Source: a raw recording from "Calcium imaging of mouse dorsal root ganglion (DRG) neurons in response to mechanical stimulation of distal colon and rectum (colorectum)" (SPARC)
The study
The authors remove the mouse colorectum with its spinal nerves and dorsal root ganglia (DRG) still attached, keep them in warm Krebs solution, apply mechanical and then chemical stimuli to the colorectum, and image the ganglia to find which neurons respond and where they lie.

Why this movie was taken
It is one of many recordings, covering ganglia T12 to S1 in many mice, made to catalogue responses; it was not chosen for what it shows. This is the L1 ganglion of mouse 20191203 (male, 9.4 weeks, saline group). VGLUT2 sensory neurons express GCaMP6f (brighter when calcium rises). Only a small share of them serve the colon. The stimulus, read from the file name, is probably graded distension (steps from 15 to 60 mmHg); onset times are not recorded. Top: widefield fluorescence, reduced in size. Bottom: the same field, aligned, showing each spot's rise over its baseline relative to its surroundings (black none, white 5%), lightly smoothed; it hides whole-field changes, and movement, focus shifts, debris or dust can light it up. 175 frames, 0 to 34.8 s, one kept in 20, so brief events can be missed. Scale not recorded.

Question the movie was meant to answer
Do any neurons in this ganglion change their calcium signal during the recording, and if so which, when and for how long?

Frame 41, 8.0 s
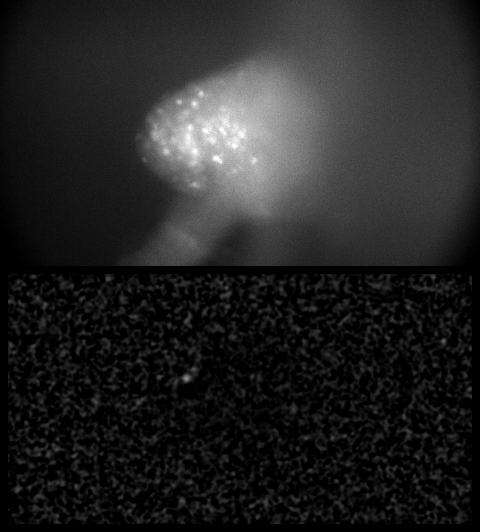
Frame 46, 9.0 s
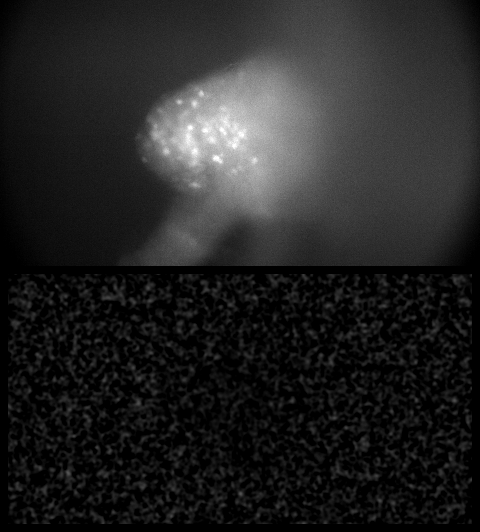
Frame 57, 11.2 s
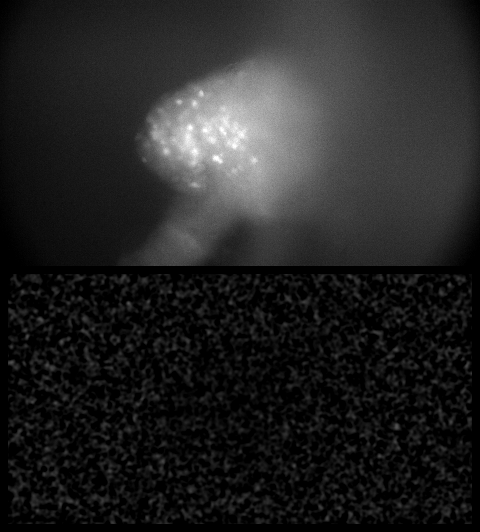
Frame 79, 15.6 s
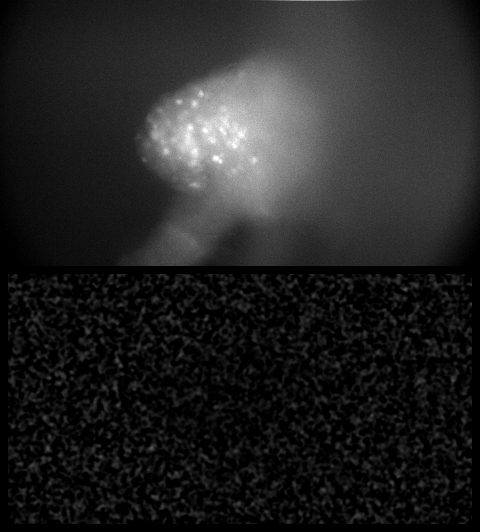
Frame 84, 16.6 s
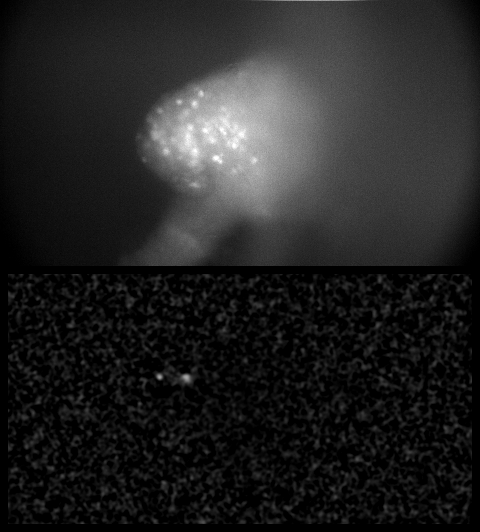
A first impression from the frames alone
Flashes within episodes often fall 0.6 s apart, so the slow rhythm could be stroboscopic. By the times in the notes, flashes fall at 8.0, 8.6, 9.8, 10.4 and 11.0 s, all on one 0.6 s grid. There are also 0.6 s pairs at 16.6 and 17.2, 18.2 and 18.8, 26.8 and 27.4, and 33.6 and 34.2 s. The second and third episodes shift between grid phases, so the regularity is imperfect. Only one frame in 20 was kept, so a very brief flash repeating at a slightly different period, or a much faster vibration, could be caught only when it coincides with kept frames. The episodes of about 2 to 3 s every 8.6 s would then be a beat with the sampling. This is inference. The slower ganglion slides and the irregular flashes argue that at least part of the envelope is real.

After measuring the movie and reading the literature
Undersampled flicker; a steady strobe is unlikely
One patch at the edge of a mouse sensory ganglion flickers faster than the kept frames can follow, probably because the tissue moves in and out of focus, but its four bursts about 8.5 seconds apart are not what a steady flash caught by slow sampling would give.

The full-rate frames that would settle this are not available, so the conclusion rests on the 175 kept frames of one patch. 

The flashes are real in the raw pixels: 18 frames by plain contrast, 21 by a matched filter, grouped in four episodes. Pairs 0.6 s apart are favoured on both measures, and no single episode carries that result. The one-frame-in-20 excerpting did not create the flashes, and neither template nor smoothing created the spacing, but excerpting certainly can distort their apparent timing. 

The pattern is not that of a firing cell: three spots brighten as three dim, often for a single kept frame, while the paper reports calcium transients lasting 1.31 s. Rocking in and out of focus is my inference; sideways shift was tested and fails.

Could the slow rhythm be a strobe effect? A strictly regular flash, even with linear frequency drift, is unlikely: simulated ones separate from quiet frames almost perfectly, the data do not. Thinning to every second frame keeps four of four episodes. Thinning to every third keeps only two, three and three and moves onsets by up to 2 s, so fine timing is unreliable; still, no flash moves into the silences. Two results favour a looser version of the reader's idea. Some fast regularity is present, since the data beat shuffles when all flashes must fit, and a vibration whose phase wanders would score like the data. I therefore leave about 20% for it.

Evidence that the episodes are real is moderate. Away from the patch, the ganglion's slow sideways speed tracks the flash envelope (r=0.48, p=0.029), as does that of another distension run shifted by 0.8 s (p=0.023), but slow position does not. The two runs' slow movements match at r=0.83, mainly through two large steps; the earlier part alone is not convincing. This match holds for one of three distension movies and neither shear movie. Stimulus timing is plausible and untested.

A field-wide jitter with apparent period 0.585 s occurs in this movie and three of five others opened. It may set the 0.6 s spacing; the phase link is weak (p=0.029, uncorrected). The flash pattern itself repeats in none of the one movie where it could be tested.

PMC7991386 already describes distension moving ganglia and creating false signals; PMC6230988 shows aliasing of fast motion in fMRI. What remains is a caution about reading timing from thinned movies.

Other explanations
Strict stroboscopic beat (steady or linearly drifting period): about 4%; it fails the tests that find simulated strobes. Fast vibration with wandering phase, its episodes partly a sampling effect: about 20%; not excluded, and the simulated wander matches the 21%; against it, 98 silent kept frames with no flash, all flashes in four windows, and the relation to slow ganglion speed. Real episodes driven by spontaneous tissue movement rather than the stimulus: about 20%; stimulus timing unknown. Calcium activity: about 2%; simultaneous brightening and dimming in a fixed pattern, return in 0.2 s, versus 1.31 s transients in the paper. Chance 0.6 s spacing within real episodes: about 4%; p<=0.001 on two measures. The time axis is uncertain (100 frames per s implied, 60 in the record, 50 in the paper), which rescales seconds but not tests in kept frames.

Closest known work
Nearest opened: PMC7991386, same preparation and known distension movement artefact; left over is only the local, very brief bright-and-dim flicker and how thinning distorts its timing. PMC6513768 (opened by keyword): same lab, 100 frames per s, 5 s steps, warns that movement must stay within a few microns. PMC6230988 (opened by keyword): fast respiration aliased into slow rat fMRI signals, shown by changing the sampling rate; same principle, but here a strict version fails. PMC9518861 (abstract only): motion-made false calcium signals. Nothing new in biology is left.

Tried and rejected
In-plane shift (2-3% explained) and a displaced-ghost model (21%). Harmonic folding preferred the slow rhythm, 0.114-0.118 Hz; the 1.63 Hz line reached 0.246 against a surrogate maximum of 0.245. The shear movie's pattern as a repeat (r=0.003). Duplicate or spliced frames: the smallest frame differences are near the mean. Withdrawn from my first draft: that the data do no better than shuffles in the strobe test, and that the repeat in another run firmly supports the whole step sequence.

